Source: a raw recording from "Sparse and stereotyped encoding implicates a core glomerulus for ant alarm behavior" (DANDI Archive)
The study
The authors image odour-evoked calcium responses in the antennal lobe, the brain's first smell centre, of living clonal raider ants (Ooceraea biroi). They ask how alarm pheromones are represented across its glomeruli and how alike this is between individuals.

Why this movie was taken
It is one of many recordings in which different ants received alarm pheromones, general odorants or paraffin oil (control). Here a worker aged 97-104 days received 3% 6-methyl-5-hepten-2-one, an alarm pheromone, from 2.3 to 7.3 s. Olfactory sensory neurons express GCaMP6s (ObirOrco-QF2, 15xQUAS-GCaMP6s; the line also carries ie1-DsRed); their axons end in the glomeruli and brighten as calcium rises. Right antennal lobe, two-photon; lateral up and anterior right, though the picture may be rotated or mirrored. Left panel: fluorescence, dim planes brightened. Right panel: rise over the first two volumes, black 0% or less to white +238%; falls are not shown. Both are maximum projections of 8 of 33 planes, 15 µm apart (35-140 µm deep), so depth is lost. Sideways shifts were corrected per plane, but movement or depth drift can still cause speckle, patches or bright edges at right. 40 volumes, about 1.2 s apart, 0 to 47.18 s; 0.385 µm per pixel; no printed clock.

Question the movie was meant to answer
Does calcium in the antennal lobe change around the odour, and if so where, when and for how long?

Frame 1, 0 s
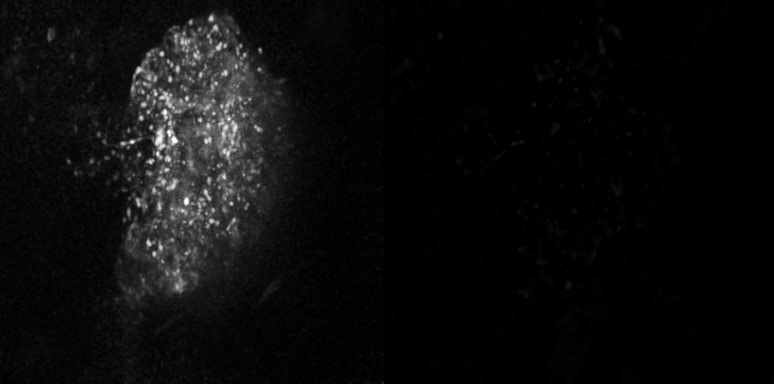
The antennal lobe is at rest in clean air, about two seconds before the alarm pheromone arrives. Olfactory sensory neurons in the antenna send their axons here, and axons carrying the same receptor generally converge on one glomerulus, where they synapse onto projection neurons and local interneurons. The clonal raider ant has roughly 500 glomeruli, so an odour can be encoded by which of them become active. When an odorant opens the receptor-Orco channels, the neurons fire, calcium enters their terminals, and GCaMP6s there brightens. The signal therefore reports the sensory input to the lobe, not the output of its projection neurons.

Resting GCaMP6s outlines an elongated lobe of diffuse neuropil studded with bright puncta, probably axonal varicosities or clumped indicator; their brightness alone does not show activity. Individual glomeruli are hard to separate because eight depths are overlaid. A beaded process and scattered puncta lie just outside one long edge, perhaps stray sensory axons.

The rise map is almost black, with only faint specks and no glomerulus-sized patch. This volume is half of its own baseline, so little rise is expected here. The test is whether 6-methyl-5-hepten-2-one will recruit a few glomeruli or many, and how long their calcium stays raised.

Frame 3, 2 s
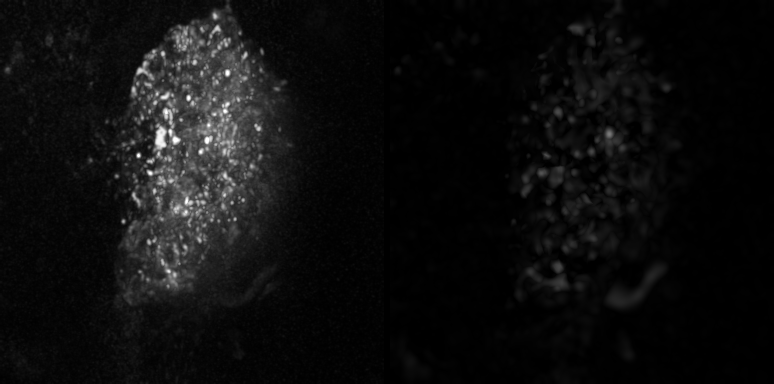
The brain has probably shifted in depth just as the pheromone pulse begins, so this volume does not yet show a clear sensory response. Vapour is due at 2.3 s and still has to reach the antenna and depolarise the neurons, leaving little or no time for calcium to build up in the axon terminals.

The lobe stayed near baseline at 1 s, then a weak, patchy rise appeared across most of it. Several features point to movement: resting puncta are replaced by others in new places, the beaded process beside the lobe has faded, and a curved structure outside the neuropil, perhaps sheath or trachea, brightens as much as the lobe. Calcium entry alone would not rearrange the anatomy this way. Muscle contraction or haemolymph flow could push the brain across the widely spaced planes.

A few compact patches near the middle of the lobe are brightest, and an early response could be hidden there. A real response should grow in the same glomeruli over the next volumes.

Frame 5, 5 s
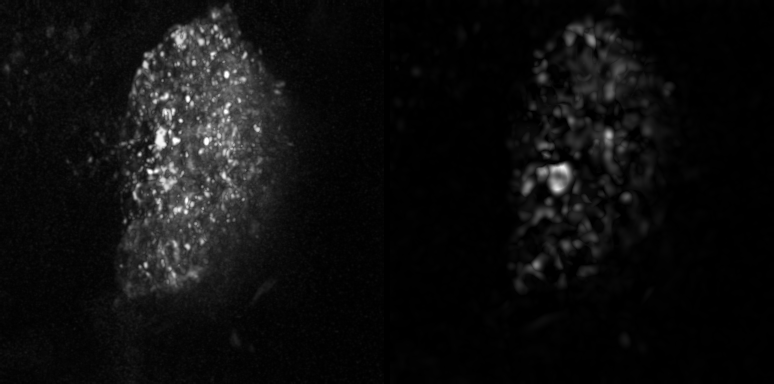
The brain is drifting farther from its resting depth while the alarm pheromone flows, so the bright patch that now appears is only weak evidence for a sensory response. A compact site about halfway along the lobe, near its beaded-process edge, climbs from faint at 2 s to clear at 4 s and brightest at 5 s, with two smaller neighbours beside it. Raw GCaMP6s rises there too. The patch is roughly 10 µm long, plausible for one glomerulus, and sustained firing plus GCaMP6s's slow kinetics could produce such a build-up.

Movement could produce it as well. Over the same volumes the resting puncta depart further from their 0 s pattern and speckle strengthens through the lobe. With planes 15 µm apart, a shift of a few micrometres could bring a bright glomerulus into a sampled plane. The curved structure outside the lobe fades meanwhile, but it may lie at another depth and so does not show that the lobe is still.

The patch does stand above the surrounding speckle, so some real calcium is possible. A sensory response should remain when the puncta return to their resting positions with odour still present.

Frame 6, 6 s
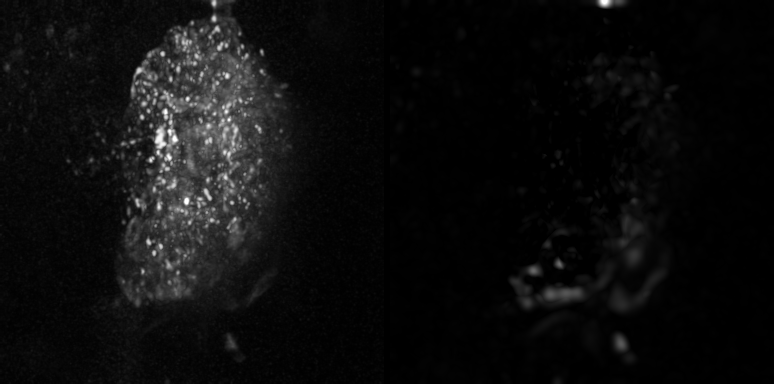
The middle of the lobe has moved back close to its resting depth while the alarm pheromone is still flowing, and in that position the first glomerulus shows no calcium above rest. The beaded process reappears much as it was at 0 s and the lobe's puncta regain most of their starting pattern, while the patch and its neighbours vanish in a single volume. GCaMP6s can lose half its signal in about 0.4-1.8 s in mouse cortex (PMC4177405), so adaptation or presynaptic inhibition could dim the terminals, but so complete a loss in 1.2 s with odour present would be surprising. The patch at 4-5 s was therefore probably mostly displaced resting anatomy, although a brief response cannot be excluded.

Only the lobe's ends and surroundings are still out of place. The largest rises lie along the far margin and beyond it, where the curved structure has returned, and a bright object has appeared off the opposite tip, where tissue has probably entered planes that were dark at baseline. Muscle contraction or gut movement may be rocking the brain; an alarm reaction is possible, but a similar shift came at 2 s, before a response was likely.

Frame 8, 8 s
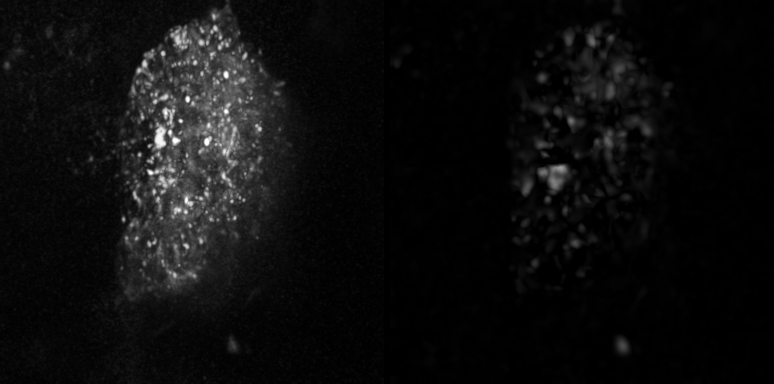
The lobe has slipped away from its resting depth again about a second after the pheromone valve closed, and the first glomerulus has returned with that slip. At 7 s, just as the odour ended, the puncta still sat near their resting pattern and the patch was hardly detectable; by 8 s the puncta have shifted and the patch is clear again, at roughly 60% of its 5 s strength, with the smaller neighbours beside it. A signal that is missing when the lobe is aligned and present when it is displaced is better explained by resting anatomy moving into the sampled planes than by calcium that persisted through the gap. Lingering vapour or delayed firing could still add a real component.

The patch has an abruptly straight edge, so its outline and height are unreliable. A small object beyond the far end is bright, although the curved structure and the far-end margin have faded, so different parts of the brain are not moving together. Fainter speckle now spreads over the lobe; shifted puncta could explain it, though weak input to other glomeruli cannot be excluded.

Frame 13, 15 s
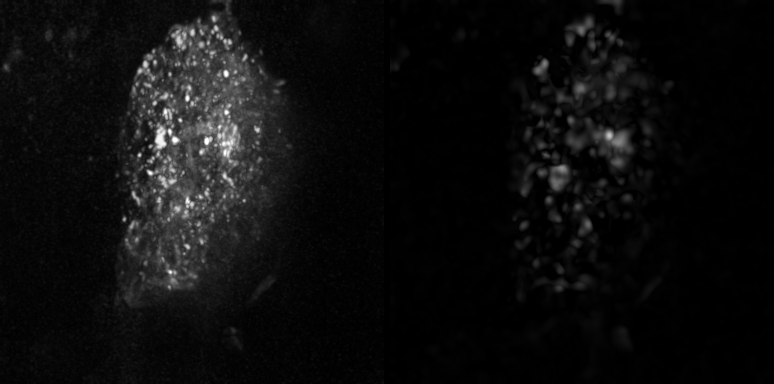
Sensory terminals in a second glomerulus, halfway along the edge opposite the first, are probably loading with calcium, starting within about four seconds after the pheromone valve closed. Raw GCaMP6s shows its oval outline, about 15 µm long, at 0, 6 and 7 s and again at 11 s. At 11 s the puncta lie close to their resting pattern, yet the same outline has brightened by roughly a tenth relative to the rest of the lobe. Displacement should change the outline, not simply make it brighter at a matched depth. Weak drive, lingering vapour or late firing could explain so slow a start; spontaneous activity and a small local drift remain possible.

The rise map, which discounts bright resting structures, shows this patch faintly at 11 s, clearly at 12 s, brightest at 13 s and weaker by 15 s. Its jump at 13 s comes with a new shift of the lobe, so that height is unreliable. A compact spot toward the near end also stands out from 13 s.

The first glomerulus persists at 10 s, nearly disappears at 11-12 s as the lobe realigns, returns with the 13 s shift and weakens by 15 s. It keeps following brain position, which again favours movement there.

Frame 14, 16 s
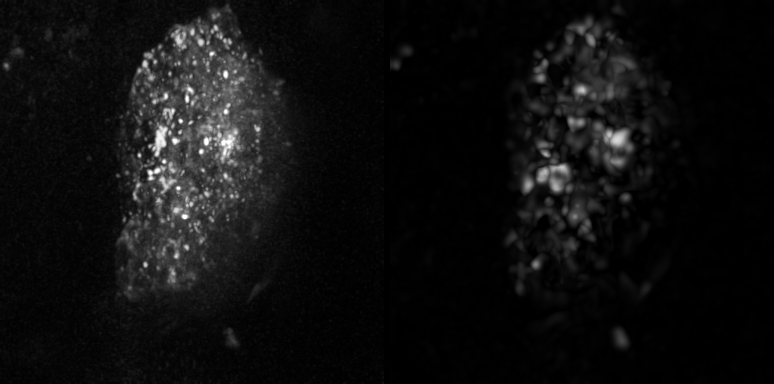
Both candidate glomeruli brighten again, almost 9 s after the pheromone valve closed, but the brain has shifted depth as well, so this volume alone is weak evidence for renewed firing. In one volume the rise strengthens in the first glomerulus, its two neighbours toward the beaded-process edge, the patch on the opposite side and the compact near-end spot. However, the object beyond the lobe's far end and spots well outside the neuropil brighten too, while resting puncta and the lobe's far margin change in raw GCaMP6s. A purely sensory response would not be expected to lift those outside structures.

The sites do not have equal standing. The first glomerulus has appeared only when the lobe was displaced, so its return needs no new calcium. The opposite glomerulus was already brighter at 11 s with the lobe close to rest, so movement is probably adding to calcium that was present. Lingering vapour, continued firing or spontaneous bursts could all sustain that calcium, and these frames cannot choose between them.

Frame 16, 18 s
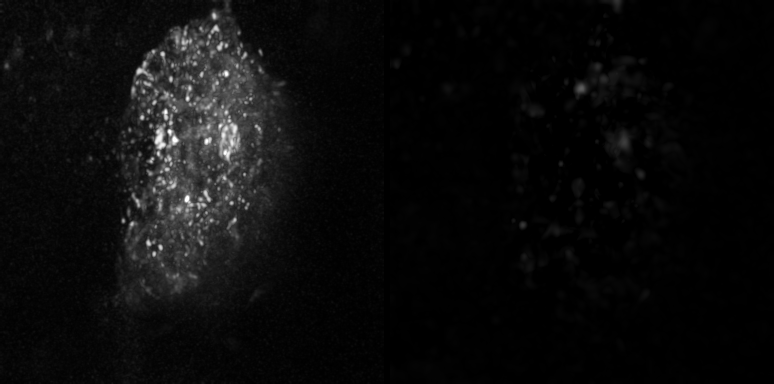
The brain has moved back close to its baseline depth, and in that position the opposite glomerulus still holds a raised signal while the first does not. Both stand out at 17 s, somewhat weaker; by 18 s the first and its neighbours vanish, the object beyond the far end disappears and speckle collapses across the lobe. Calcium decay should not remove a structure outside the neuropil, so realignment explains that abrupt loss and confirms that the first patch depends on brain position.

The opposite patch shrinks to a faint haze in the rise map, but raw GCaMP6s tells more. Its oval outline is the one seen at 0 s, now about 10% brighter, although similar-sized areas elsewhere have dimmed by about 7%. The compact spot toward the near end also remains above rest, and together these are the strongest sites left inside the lobe. Lasting calcium in these terminals, about 11 s after the valve closed, is now the better explanation for the opposite glomerulus and possible for the near-end spot; a small local drift is the main alternative. Why sensory input should build so late is not shown; lingering vapour or slow receptor drive are guesses.

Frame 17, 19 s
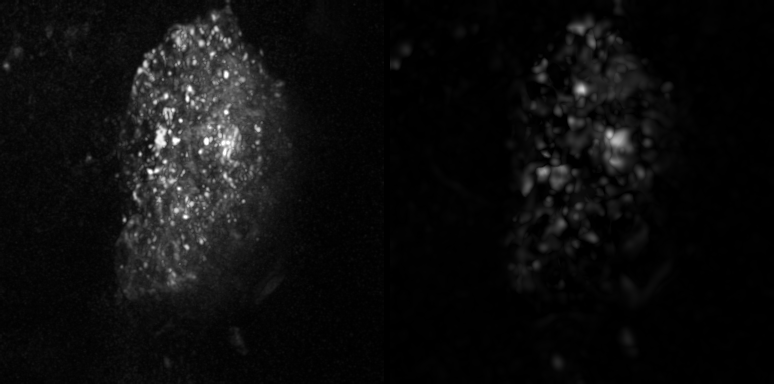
The brain has slipped out of its baseline depth again, about 12 s after the pheromone valve closed, so this is not good evidence for a new burst of sensory firing. In one volume the rise returns at the first glomerulus, its neighbours toward the beaded-process edge and the opposite patch, while speckle spreads across the lobe. The curved structure and two objects beyond the far end reappear with them, and resting puncta rearrange in raw GCaMP6s. Odour-driven calcium would not do this outside the neuropil.

The first site once more comes back only with displacement. The opposite patch lies over the oval glomerulus that was already brighter than rest at 18 s, so its larger rise probably combines lasting calcium with a change of depth. The compact spot toward the near end held its place through 18 s and is now brighter, so it may carry some real calcium too, though movement probably adds to it.

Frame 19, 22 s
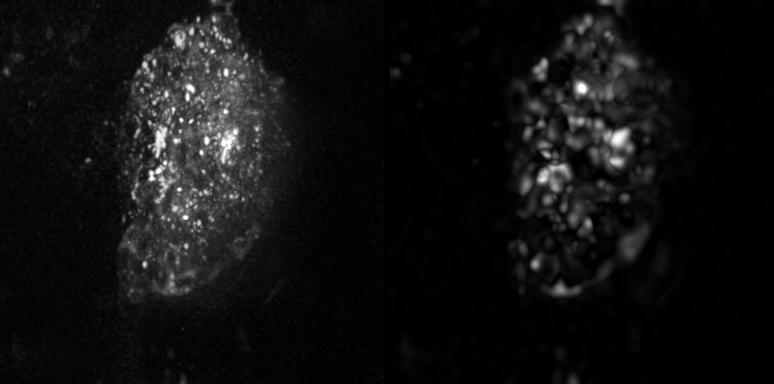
The brain is probably sliding steadily through depth, about 14 s after the pheromone valve closed, rather than the sensory axons starting a new response. Over three volumes the rise spreads through most of the lobe, but the surrounding anatomy changes with it. The curved structure outside the neuropil strengthens at 21 s, then fades at 22 s as the lobe's own far margin becomes a continuous bright rim, also visible in raw GCaMP6s. Objects beyond both ends change too. Such a sequence suggests travel in one direction, perhaps from slow muscle contraction or haemolymph pressure.

The first glomerulus and its neighbours climb gradually as the lobe's puncta move away from their resting pattern. The far-margin rim resembles the one at 6 s, when the first glomerulus was absent, but then the middle of the lobe lay near rest and now it is displaced; that difference is enough to explain the patch. The opposite patch jumps by 21 s and then holds over its bright oval, and the compact near-end spot climbs to its strongest so far. Both had outlasted realignment at 18 s, so their signals probably mix calcium with displacement in unknown proportion.

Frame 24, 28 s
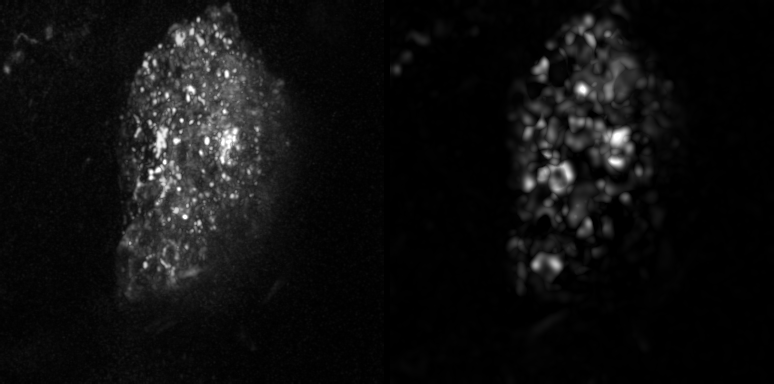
The brain has probably settled at a displaced depth, with its far end still rocking, while the pattern of apparent sensory input changes little 15-21 s after the pheromone valve closed. The first glomerulus and its neighbours keep nearly the same shape and strength throughout, which fits a lasting offset from baseline anatomy. The opposite patch is just as steady, but it had brightened before this shift, so lasting calcium may contribute; in another ant of this study, the response to a strong general odour outlasted a 5 s pulse by more than 20 s. The near-end spot fades by about 15% from 22 s although the lobe stays displaced, a hint of calcium being cleared.

The far margin's bright rim disappears at 23 s, returns by 25 s and is gone by 28 s, so the one-way slide I proposed at 22 s now looks wrong. Planes scanned at different moments may catch different parts of this motion.

A third patch, near the far end, grows from one spot into a bright pair by 24 s and then holds. It begins as the lobe moves, so displacement is likelier than direct odour drive. A thin, looping process beyond the near end also emerges by 28 s, further evidence that tissue has shifted.

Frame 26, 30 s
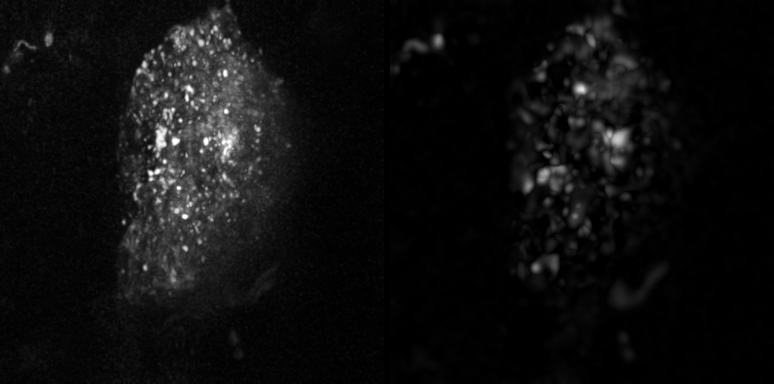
The brain has probably shifted again, about 22 s after the pheromone valve closed, ending the plateau I described at 28 s. Apparent sensory input weakens across the lobe, but not all at once. The opposite patch dims by 29 s and then holds, while the first glomerulus keeps its bright rim until 29 s and by 30 s has broken into smaller, dimmer pieces. The third patch also shrinks. Late calcium clearance could contribute, but it would not erase the oval outlines at the far end in raw GCaMP6s or bring back the curved structure outside the neuropil, both of which happen by 30 s.

The thin, looping process beyond the near end strengthens in both signals, and a round swelling on it is now bright. It is separate from the beaded process, which met the lobe's mid-edge at 0 s and is barely visible now. Its appearance suggests that tissue outside the lobe is also entering the sampled planes, though calcium in a stray sensory axon is possible. The near-end spot keeps fading gently and shows no sharp loss at 30 s, which fits slowly clearing calcium better than the shift that broke up the first glomerulus, though a local change of depth could look the same.

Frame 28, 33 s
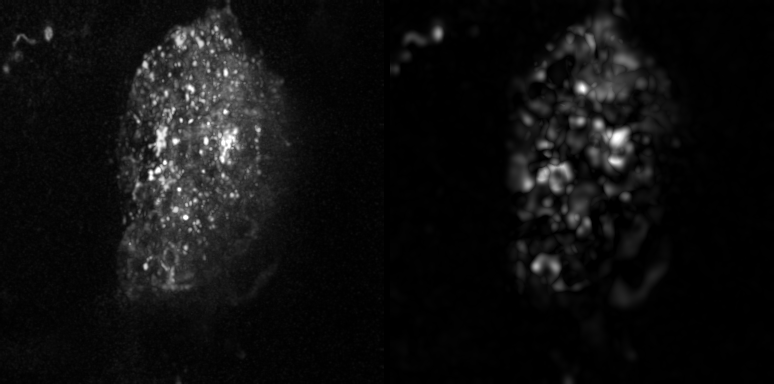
The same sites regain their apparent sensory input about 24-25 s after the pheromone valve closed, most likely because the brain moved again rather than because receptor neurons fired anew. By 31 s the first glomerulus has recovered its bright-rimmed shape from the plateau, the third patch is again a bright pair, and the opposite patch strengthens; all three hold at 33 s. A return to the same shapes within a single volume fits tissue sliding back to a similar offset. For the opposite glomerulus, this means that depth changes the size of the signal even if some calcium lies beneath it. At the far end, raw GCaMP6s now shows oval outlines and a thin process, while one object beyond that end fades and another appears farther out.

The curved structure vanishes at 31 s and returns at 33 s while the patches barely change. It therefore does not report the depth of the whole lobe, perhaps because it lies in a different plane. Spontaneous firing remains possible but untested.

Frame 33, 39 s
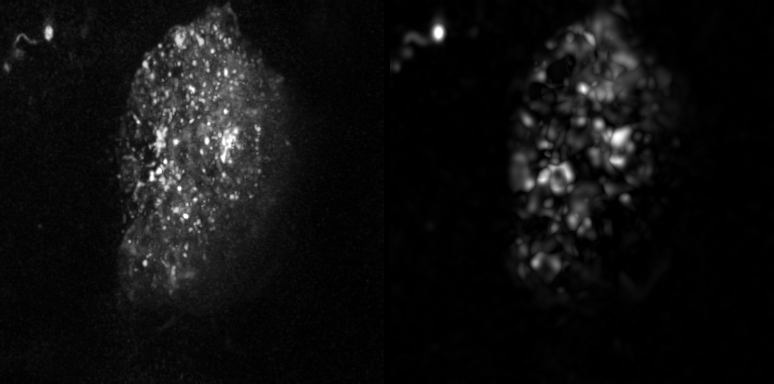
The lobe's centre has probably settled near a fixed offset from its baseline depth while its far end keeps moving, so no new sensory response is evident 27-32 s after the pheromone valve closed. The opposite patch holds its shape and strength. The first glomerulus dims by about a quarter at 34 s, just as the far margin's bright rim appears, and recovers by 35 s when the rim is gone. The curved structure fades, returns at 38 s and nearly vanishes by 39 s while the centre stays steady. Parts of the brain can therefore rock without disturbing the central pattern, but the centre is not wholly isolated from that motion.

The near-end spot falls by roughly a fifth from 33 to 39 s. A steady decline while the displaced anatomy around it holds is what slowly clearing calcium would look like, although a slight local drift could do the same. The opposite glomerulus shows no such fall, so it could be held up by continued input, by displaced anatomy, or by both.

A swelling on the looping process beyond the near end has brightened steadily since 29 s and stays high. If the process is a stray sensory axon, this could be calcium, but drift into focus is likelier.

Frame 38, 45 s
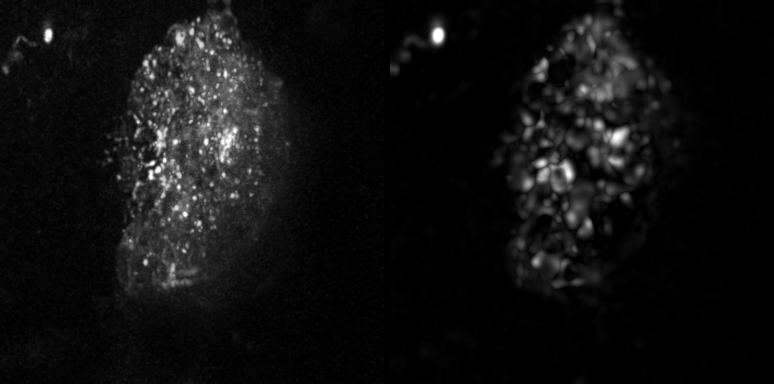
The lobe's centre has probably rocked briefly out of its displaced position and back 33-35 s after the pheromone valve closed, with no convincing new sensory response. At 41 s the first glomerulus dims and loses part of its bright rim, its edgeward neighbours weaken, and the third patch shrinks to one main spot; by 42 s all have largely regained their earlier shapes. Synchronised bursts in these axons are possible, but one displacement more simply explains losing and recovering the same outlines, much as at 30-31 s. The opposite patch barely changes, so the movement may have spared its depth or missed the moment its plane was scanned. The near-end spot continues its slow fade.

From 42 s, puncta outside the beaded-process edge show a clear rise, and by 44 s the far margin has a bright rim again. Both suggest continuing tissue movement. The swelling on the looping process beyond the near end stays high, so it still cannot separate calcium from a lasting shift.

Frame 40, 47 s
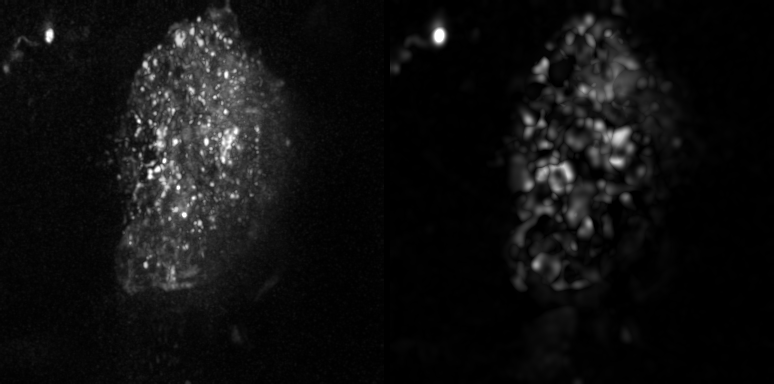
The sensory axons show no convincing new response 38-40 s after the pheromone valve closed, and the brain is still rocking at the end of the recording. The opposite and third patches barely change, while the first glomerulus and its edgeward neighbours dim slightly by 47 s. Outside the neuropil, the curved structure and an object beyond the far end appear at 46 s. The far margin's bright rim vanishes then and returns at 47 s, as the puncta outside the beaded-process edge fade. Calcium in the lobe's axons cannot explain that exchange of tissue.

The best candidate for lasting sensory input is the opposite glomerulus, which kept its outline and was brighter at 11 and 18 s, when the lobe lay near rest; my confidence is moderate. The near-end spot is a weaker candidate: it has fallen to less than half its 22 s peak while the centre stayed displaced, as slowly clearing calcium would. The first glomerulus was absent at 6-7, 11-12 and 18 s and is better explained by displacement. Because the brain has not returned to its baseline depth since 18 s, the end of any response cannot be dated. Paraffin oil trials in this ant would show which changes need the pheromone.

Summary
Olfactory sensory neurons carry odour signals from the antenna into the glomeruli of the antennal lobe. GCaMP6s in their axon terminals reports calcium entry there, that is, sensory input rather than the lobe's output. At 0 s the lobe was quiet, with bright resting puncta. The brain then moved repeatedly through depth. One site near the beaded-process edge brightened from 2 to 5 s while pheromone flowed, but it vanished at 6-7, 11-12 and 18 s, whenever the lobe returned close to its resting pattern, and came back each time the lobe was displaced. A glomerulus on the opposite side behaved differently: its oval outline was unchanged at 6-7 s, brighter at 11 s and brighter still at 18 s, even though the lobe was near rest each time. A small near-end spot was also raised at 18 s, peaked at 22 s and had faded by more than half at 47 s. After 18 s the lobe stayed displaced, so much of the late pattern, including a third patch, is probably resting anatomy in new planes.

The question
Probably yes, but later and elsewhere than the first bright patch suggests. The best candidate is the opposite glomerulus, starting between about 8 and 11 s, after the odour valve closed, and lasting at least to 18 s; its end cannot be dated. Confidence is moderate. In a second recording of this ant with the same pheromone, the same glomerulus again brightened slowly with its outline preserved, by roughly 30% at about 18 s, while it did not brighten with 4-methyl-3-heptanol. Two other ants given this pheromone also show a mid-lobe glomerulus brightening late. The first site fails the same test: it stayed low at 5 s in the repeat and appeared with 4-methyl-3-heptanol. A brief real component at 5 s, when it exceeded what the surrounding shift predicts, cannot be excluded. No paraffin oil trial was compared, so the pheromone is not proven to be the cause.

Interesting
1. The candidate input is sparse and slow. Sparse coding fits earlier work, in which only a few of about 500 glomeruli responded to two other alarm pheromones (PMC11265976). The delay is less expected, since in another ant a strong general odour raised calcium across the lobe by about 5 s. Slow vapour delivery at 3%, weak receptor drive or lingering odour could explain it. Confidence is low for the cause. Dose series with vapour measured at the antenna, and paraffin oil controls, would test this.

2. A swelling on a thin, looping process beyond the near end brightens from 29 s and is among the strongest rises at 47 s. It is separate from the beaded process at the lobe's mid-edge. It could be a sensory axon accumulating calcium or tissue entering focus. Confidence in calcium is low. Denser depth sampling, with a calcium-insensitive label in the same axons, would separate these.

3. The lobe does not move as one block: at 6 s its middle lay near rest while its far margin and surroundings were displaced. Uneven tethering, muscle pull or haemolymph pressure could explain this, as could planes scanned at different moments. Confidence is moderate for movement, low for its cause. Simultaneous body video and faster imaging in clean air would test it.

